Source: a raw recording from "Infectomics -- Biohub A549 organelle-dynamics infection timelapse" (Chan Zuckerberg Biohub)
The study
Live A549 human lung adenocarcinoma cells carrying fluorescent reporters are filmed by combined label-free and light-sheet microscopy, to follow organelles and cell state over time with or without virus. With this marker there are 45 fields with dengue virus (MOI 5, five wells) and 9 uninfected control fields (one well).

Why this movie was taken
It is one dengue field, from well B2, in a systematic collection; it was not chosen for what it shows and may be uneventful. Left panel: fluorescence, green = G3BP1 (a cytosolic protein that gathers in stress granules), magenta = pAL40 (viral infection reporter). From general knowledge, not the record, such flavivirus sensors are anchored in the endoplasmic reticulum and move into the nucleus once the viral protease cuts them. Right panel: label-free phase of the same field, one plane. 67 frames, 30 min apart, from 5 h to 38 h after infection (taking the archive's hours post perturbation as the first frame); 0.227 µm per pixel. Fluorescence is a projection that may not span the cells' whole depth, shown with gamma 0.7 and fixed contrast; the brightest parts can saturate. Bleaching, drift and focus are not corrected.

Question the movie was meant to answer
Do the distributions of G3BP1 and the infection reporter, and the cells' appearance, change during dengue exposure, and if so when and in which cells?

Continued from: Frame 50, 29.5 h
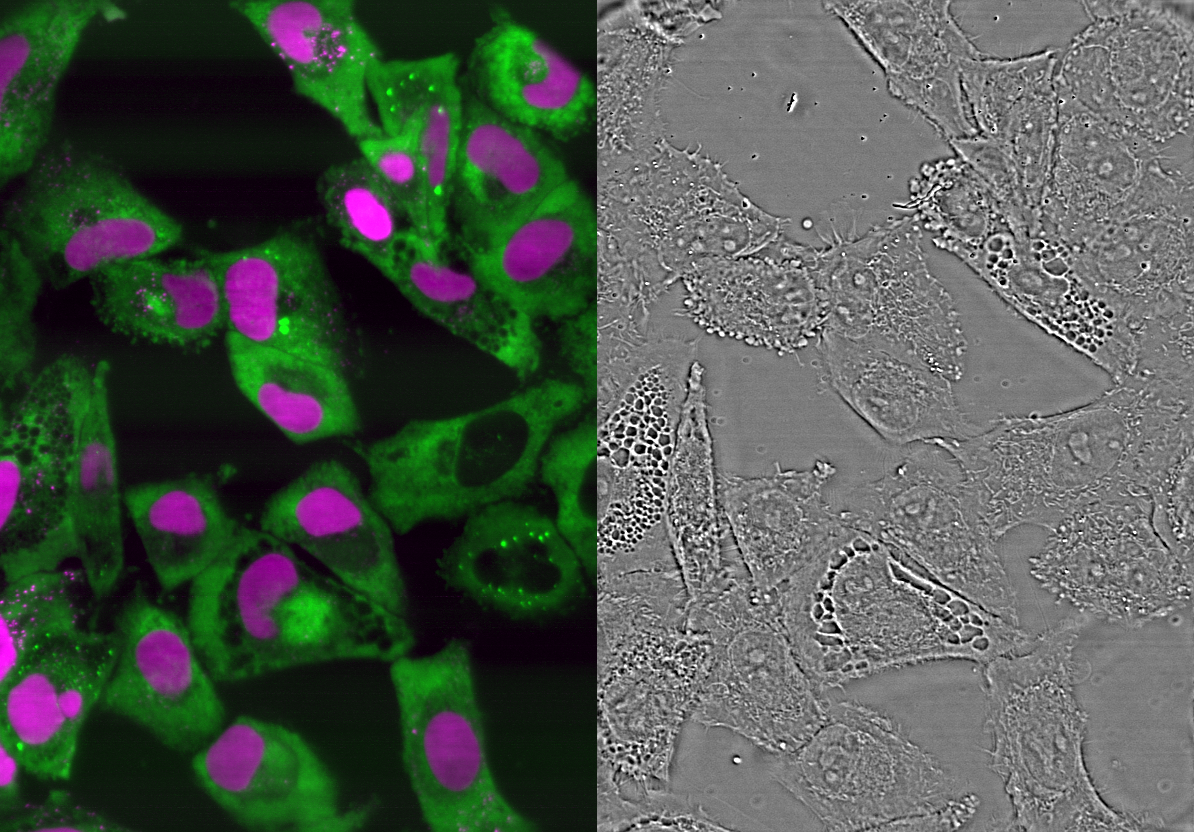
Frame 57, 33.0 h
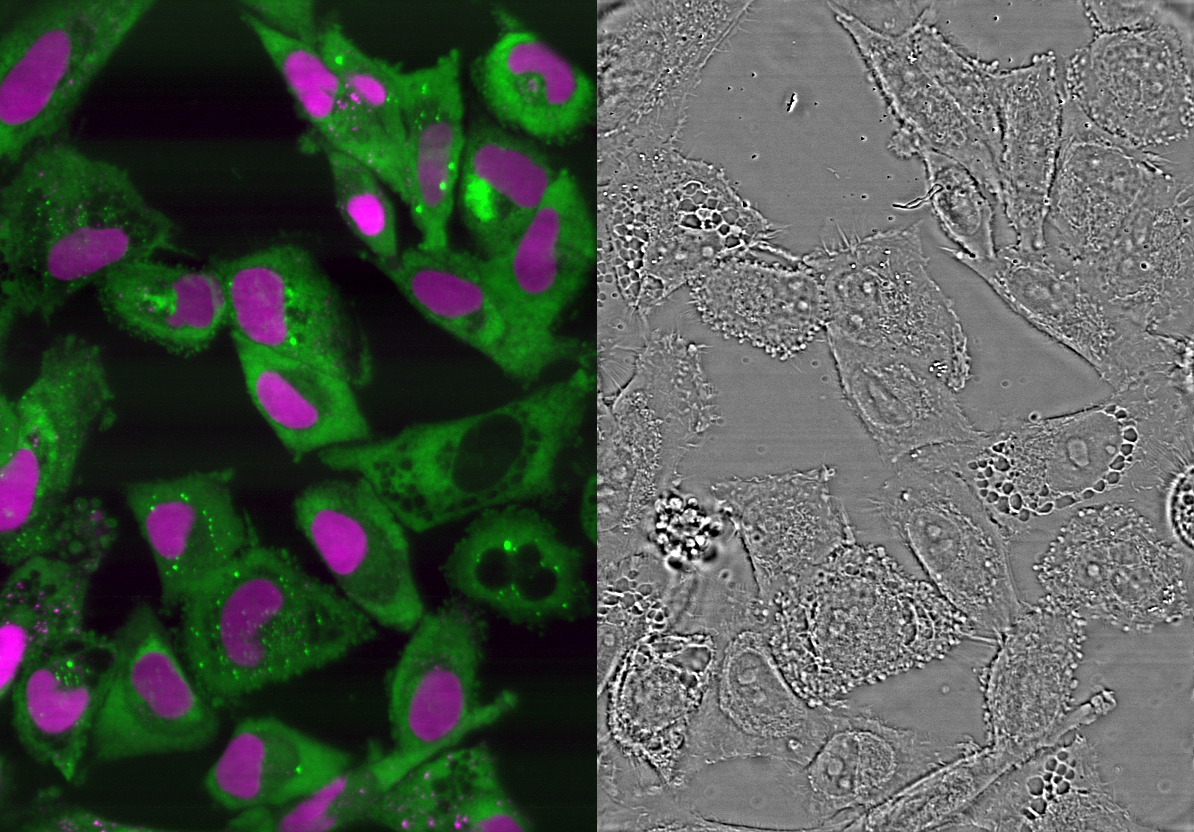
The slender cell beside the left-edge cell now dies, the first clear death here. It had vacuolated at 27.5–28.5 h and carried small G3BP1 granules from about 29 h; it retracts by 32.0 h, rounds, and by 33.0 h is a cluster of blebs with its nuclear pAL40 outline gone. Such breakup suggests apoptosis, perhaps after unresolved stress, though caspase activity is unseen.

Elsewhere vacuolation often resolves and granules follow. The left-edge cell clears its vacuoles by 31.0 h, then gains granules. Between 31.0 and 32.0 h the ring-bearing cell loses most of its vacuoles and its juxtanuclear G3BP1 patch while small granules fill its cytoplasm. The patch is thus reversible and may have released G3BP1 for them. Another dense patch builds beside an upper-right nucleus. The sequence is not obligatory: the cell below clears without granules, and the compact cell above forms them without obvious vacuoles. Swelling and condensation can also coincide: the lower-left cell gains vacuoles and granules together from 29.5–30 h and keeps both, and the second responder, vacuolated from 31.0 h, fills with granules at 32.0 h.

The upper G3BP1-rich cell vacuolates by 32.0 h with almost no pAL40, so this swelling needs no visible sensor signal.

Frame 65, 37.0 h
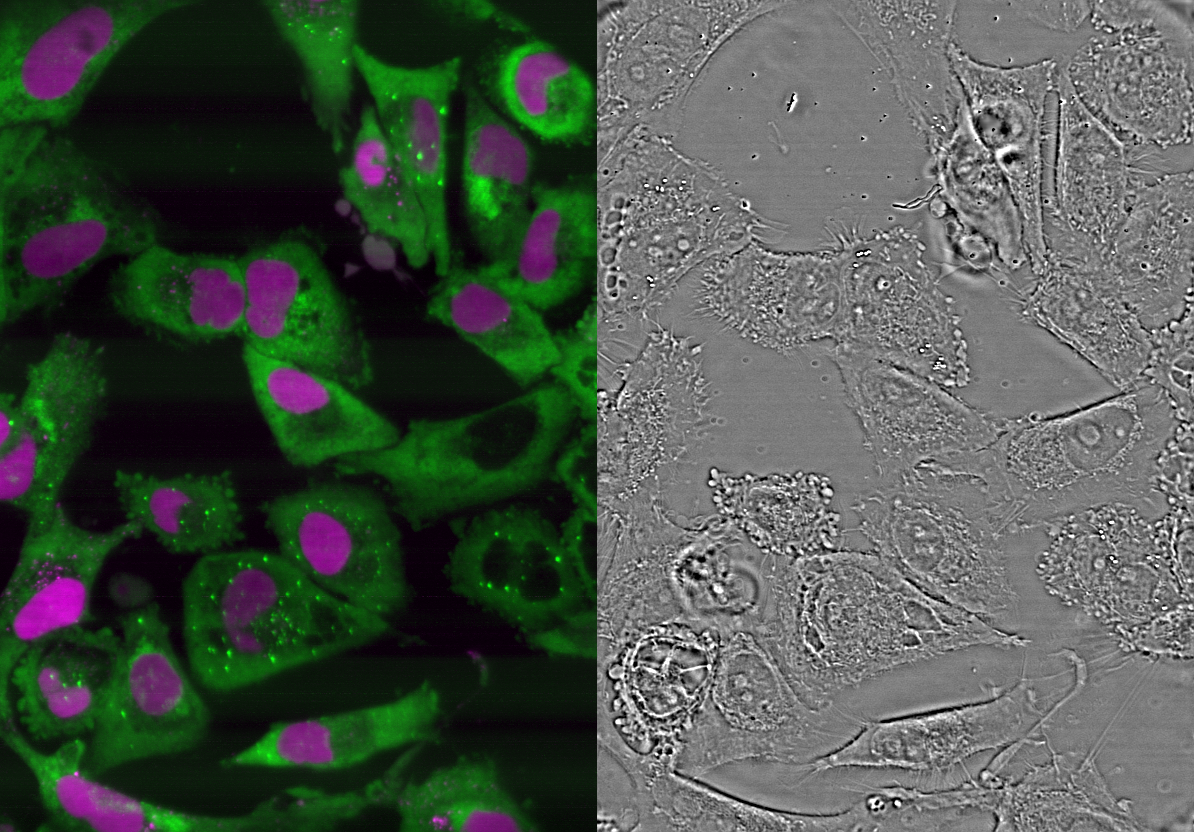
Cell death now spreads to a second cluster. Near the top, the cell with the small nucleus breaks into blebs by 35.0 h, and its compact neighbour, probably the slowly respreading daughter, rounds and loses its bright pAL40 nucleus by 35.5 h. The compact cell showed no obvious G3BP1 granules first, so visible condensation is not required before death. Its remains persist as pale bodies. The spread cell adjoining this cluster retracts against the debris and its nucleus becomes notched, from compression or perhaps engulfment. The earlier slender corpse balloons into a faint sphere by 36.5 h, as expected if its membrane fails after apoptosis.

Survivors show that the stress responses are separable. The upper G3BP1-rich cell clears its vacuoles within half an hour, by 33.5 h, and stays granule-free. The formerly ring-bearing cell holds granules for the full 4 h, at least as long as its own first episode, whereas other cells cleared theirs within an hour. The lower-left cell keeps large vacuoles and granules side by side throughout. The ring-bearing cell's upper-right neighbour, strongly pAL40-positive throughout, first shows clear granules at 37.0 h, so the delay after sensor accumulation varies widely.

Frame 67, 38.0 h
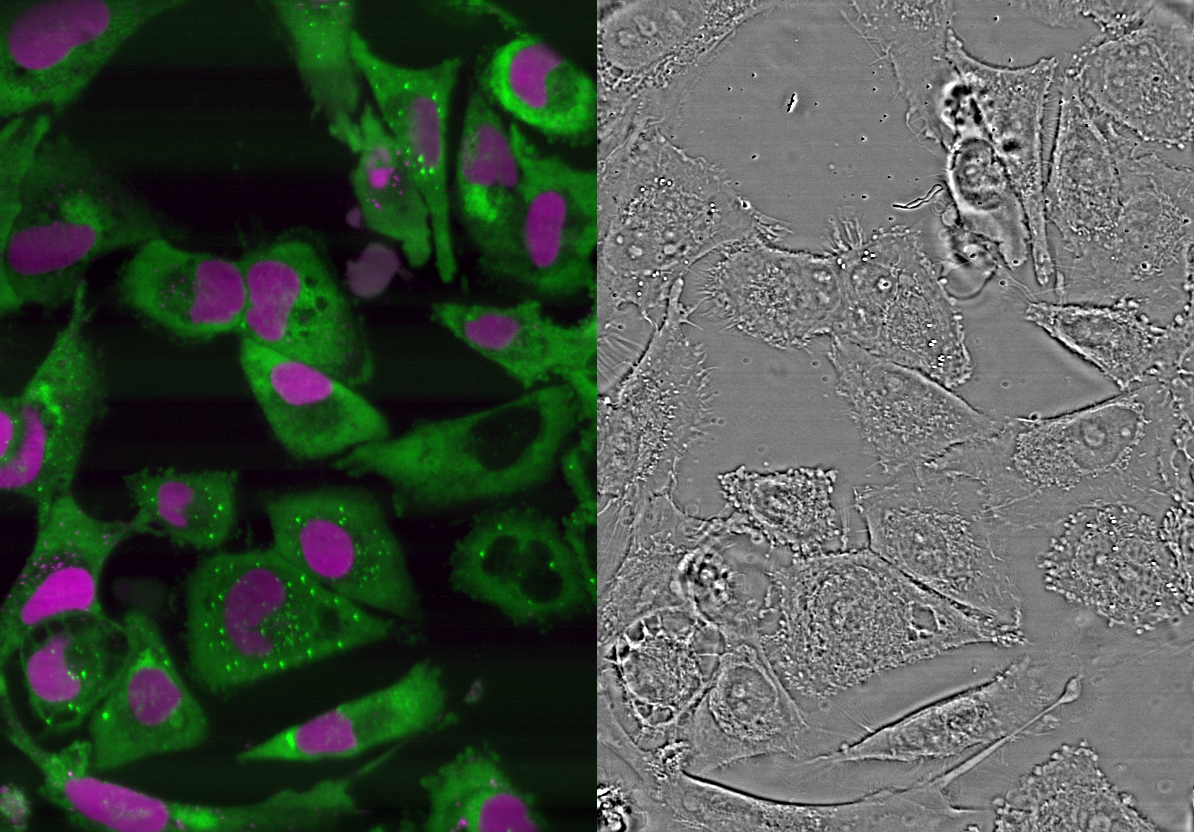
Granule-bearing cells remain stressed to the end, and vacuolation and condensation can persist together. In the lower-left cell, surface blebs give way to a smooth, round margin by 37.5 h, and by 38.0 h its large G3BP1-free vacuoles, present for hours, are spread around the periphery while bright granules persist. Its nucleus still holds pAL40, so it is not overtly dying; osmotic swelling or failed membrane recycling are possible causes. The second responder has cleared its vacuoles. The formerly ring-bearing cell and its upper-right neighbour keep many granules.

Near the top, the cell against the corpses loses its broad nuclear pAL40 signal by 37.5 h, leaving a small dense body beside a refractile round mass in phase. This is probably nuclear collapse in a third dying cell of that cluster, though overlapping debris confuses it. The adjoining narrow cell keeps bright granules.

Nuclear pAL40 has also faded in surviving cells, by about half in those followed from 25 h. Reporter signal in uninfected cells does not fall over the same hours, so bleaching is unlikely; reduced reporter synthesis under translation arrest is a plausible guess.

Overall, nuclear sensor usually precedes granules, but neither predicts division, swelling or death. Uninfected fields keep dim nuclei and show no comparable granules or vacuoles, so dengue is the likely cause, though only one control well is available.

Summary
Dengue's protease should free the pAL40 fragment for nuclear import, while G3BP1 condenses with untranslated mRNA when translation stalls. At 5 h the A549 cells hold diffuse G3BP1 and mostly perinuclear pAL40 puncta. Nuclear pAL40 brightens in some cells by 10 h, is strong but uneven at 12.5 h, and fills most reporter-bearing nuclei by 18.5–25 h. It then fades by about half in followed survivors by 38 h. Cells keep migrating and dividing; mitosis disperses the sensor and daughters re-concentrate it.

G3BP1 granules start in one strongly pAL40-positive cell at 13 h, then appear cell by cell, often dissolving and returning, probably as translation stalls and restarts. From 25 h, vacuolation passes asynchronously between cells; it usually resolves but can persist alongside granules. One cell that had vacuolated dies by 33 h and a cluster near the top follows from 35 h, probably by apoptosis. At 38 h many spread cells survive, some with granules. PKR signalling and ER stress are plausible drivers, but neither is seen.

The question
Largely answered for this field. Both distributions change during dengue exposure. pAL40 becomes nuclear from about 10 h in most cells with visible reporter (compare 5.0, 12.5 and 18.5 h). G3BP1 condenses from 13 h in a minority, with more responders later (18.5, 25.0 and 38.0 h). Cell appearance changes later: vacuoles from 25 h, death from about 32–33 h. Nuclear sensor usually precedes granules, but the delay ranges from hours to most of the movie, many positive cells stay granule-free, and the pAL40-poor G3BP1-rich cells form granules without visible sensor.

Uninfected cells do not follow this course. In three control fields nuclei stay dim: area with strong, nucleus-sized pAL40 signal is about 100 µm² or less from 12.5 to 25 h, against peaks of roughly 1,900–2,300 µm² in this field and two dengue fields from other wells. No comparable granules or vacuoles were seen in the control frames sampled, whereas the other dengue fields also develop granules, vacuoles and deaths. Dengue is therefore the likely cause, and background cleavage alone an unlikely one. The controls come from a single well, and infection of any one cell is not shown independently.

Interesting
1. Granules pulse. The first responder's sister assembles them by 20.5 h, clears by 21.5 h and reassembles by 22.5 h. This could reflect PKR–GADD34 feedback, as proposed for hepatitis C (PMC4996823). The pulses are clear, the mechanism a guess. Faster imaging with a translation reporter, plus PKR knockout or ISRIB, would test it.

2. Vacuolation is usually transient and passes between cells, including a cell with almost no visible pAL40 at 32 h; the slender cell that died by 33 h had vacuolated at 27.5–28.5 h. In Zika infection, extensive ER-derived vacuoles precede paraptosis-like death (PMC6971992), but most cells here recover. ER swelling, macropinocytosis or an endosomal fault remain possible. Recovery is well supported, origin unknown. ER and endosome markers and fluid-phase dextran would separate these; dengue RNA staining would show whether pAL40-poor cells are infected.

3. A dense juxtanuclear G3BP1 patch (forming from 23 h, dense at 25.0 h) outlasts small granules beside an indented nucleus, then disappears by 32 h as granules return. It may be G3BP1 at replication membranes or the centrosome. Its distinct behaviour is moderately certain, its identity not. Staining for double-stranded RNA, NS3, eIF3 and pericentrin, with FRAP, would identify it.

